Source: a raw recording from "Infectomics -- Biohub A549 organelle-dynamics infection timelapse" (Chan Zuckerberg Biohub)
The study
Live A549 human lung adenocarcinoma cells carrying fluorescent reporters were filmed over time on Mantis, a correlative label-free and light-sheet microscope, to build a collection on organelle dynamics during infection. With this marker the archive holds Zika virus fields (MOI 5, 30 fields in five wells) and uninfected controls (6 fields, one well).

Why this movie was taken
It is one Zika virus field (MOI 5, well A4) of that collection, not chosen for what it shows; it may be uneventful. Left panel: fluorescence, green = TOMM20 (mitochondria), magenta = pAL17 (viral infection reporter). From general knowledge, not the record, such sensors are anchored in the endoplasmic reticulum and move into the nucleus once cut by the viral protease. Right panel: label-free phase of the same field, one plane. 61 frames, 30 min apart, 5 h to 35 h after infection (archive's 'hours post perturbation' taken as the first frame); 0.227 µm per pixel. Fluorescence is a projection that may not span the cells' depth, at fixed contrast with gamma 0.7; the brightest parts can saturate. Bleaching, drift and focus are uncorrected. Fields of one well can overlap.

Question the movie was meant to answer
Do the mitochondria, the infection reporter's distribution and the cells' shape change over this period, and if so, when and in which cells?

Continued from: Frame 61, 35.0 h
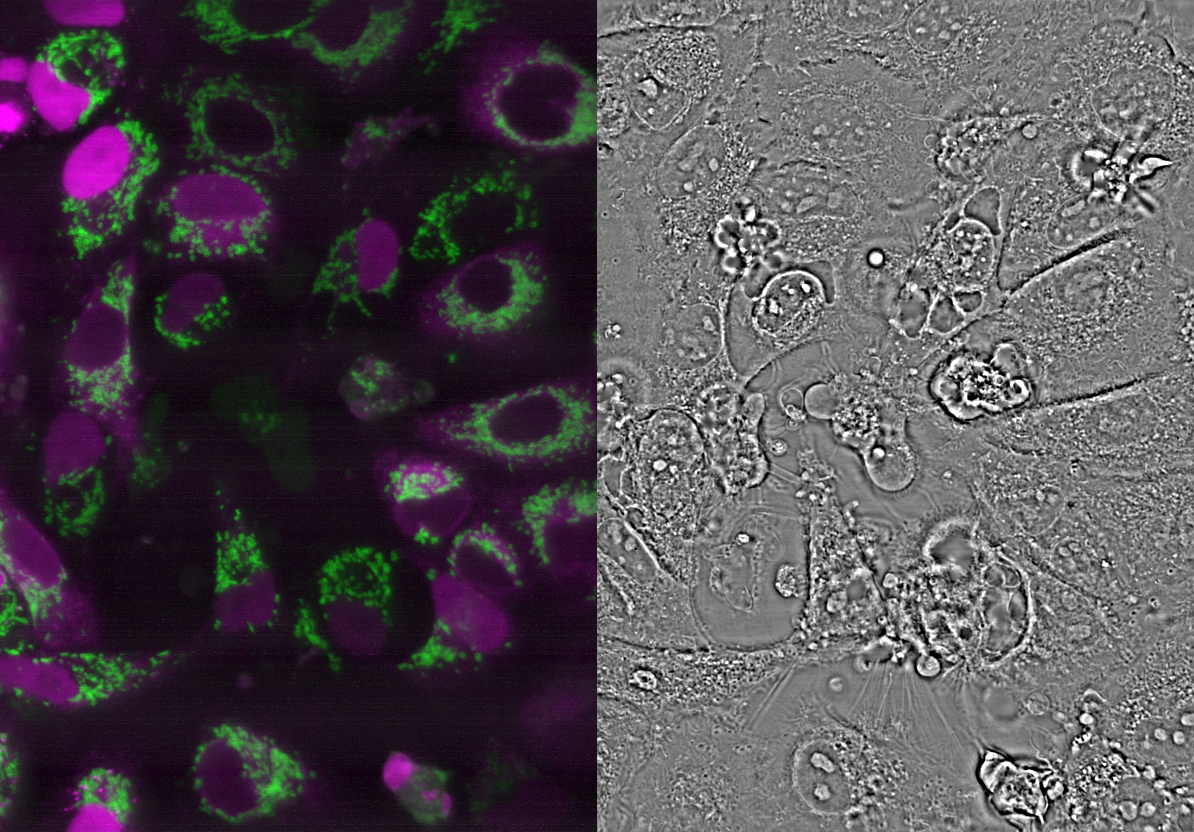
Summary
These A549 cells migrate and divide, many move their infection reporter into the nucleus, and increasing numbers die. At 5 h most are spread, with threadlike perinuclear mitochondria and pAL17 brighter in cytoplasm than nucleus, as in uninfected cells. Until about 17 h, crawling and division close the gaps. At mitosis, envelope breakdown mixes pAL17 and mitochondria disperse; within an hour, daughters re-form mitochondrial rings.

Reporter release starts early. Around the gaps, nuclear pAL17 overtakes cytoplasm at about 11 h, mostly without division; by 13.5 h about ten nuclei stand out, and by 17.5 h the strongest cells have almost emptied their cytoplasm. Similar sensors enter nuclei once viral protease frees them from the ER, from about 8 h in dengue infection [PMC9640912]. From 18 h cells bleb, shrink and lose signal, probably by apoptosis; deaths become frequent after 26 h, yet division continues to 34.5 h. Apoptosis of Zika-infected A549 cells is usually reported near 48 h or later [PMC8835863], so these deaths are early.

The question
Yes for the reporter and cell shape, and only weakly for mitochondria. Nuclear pAL17 rises around the gaps from about 11 h, at the upper left from 15.5 h to a plateau near 28 h, and in the lower cell of the right-hand stacked pair by 32 h; many right-hand nuclei stay dark to the end. Two fields from other infected wells show the same filling from about 12 h. Two uninfected fields show only slow fading, with nuclei mostly dimmer than cytoplasm, so viral protease is the likely cause. Shape changes before 18 h fit migration and mitosis; later blebbing is mostly death, rare in the uninfected fields. Mitochondria form one-sided clumps and caps, and shorter rods in some cells at 24 and 35 h. Uninfected cells also form caps, and many cells keep threads, so general fragmentation, reported in neural cells after 24 h of Zika infection [PMC7785723], is not evident here.

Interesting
1. Cells of one field release reporter up to 20 h apart, some beside others that never do. Differences in virus received, interferon response or second-round infection could explain this. I am confident of the spread in timing, not its cause. NS3 and double-stranded RNA staining, a protease-dead sensor and blocking of re-infection would test it. Filled nuclei are often indented beside mitochondrial caps, but uninfected nuclei can flatten beside caps too, so shape alone does not mark infection.

2. Death does not simply follow reporter release. Filled cells die from 18 h, but so do cells with dark nuclei (19.5 and 31 h) and pAL17-negative ones, while the brightest upper-left nuclei survive to 35 h. Bystander signals, or infection the sensor misses, are possible, with moderate confidence. Caspase reporters with single-cell viral staining would separate them.

3. Two compact cells sit inside clefts bordered by a curved neighbour (24 h); one dies by 27.5 h, and a rounded cell remains in a crescent-shaped space at 35 h. Entosis-like enclosure is plausible, with low to moderate confidence. Three-dimensional membrane imaging and ROCK inhibition would test it.

4. Some dying cells, including a pAL17-negative one, turn networked TOMM20 into diffuse haze, and that one swells into lobes rather than shrinking (27–35 h). This suggests lytic death or late membrane failure. I am confident of death but not mechanism. Membrane-impermeant dye and caspase or necroptosis inhibitors would distinguish these.

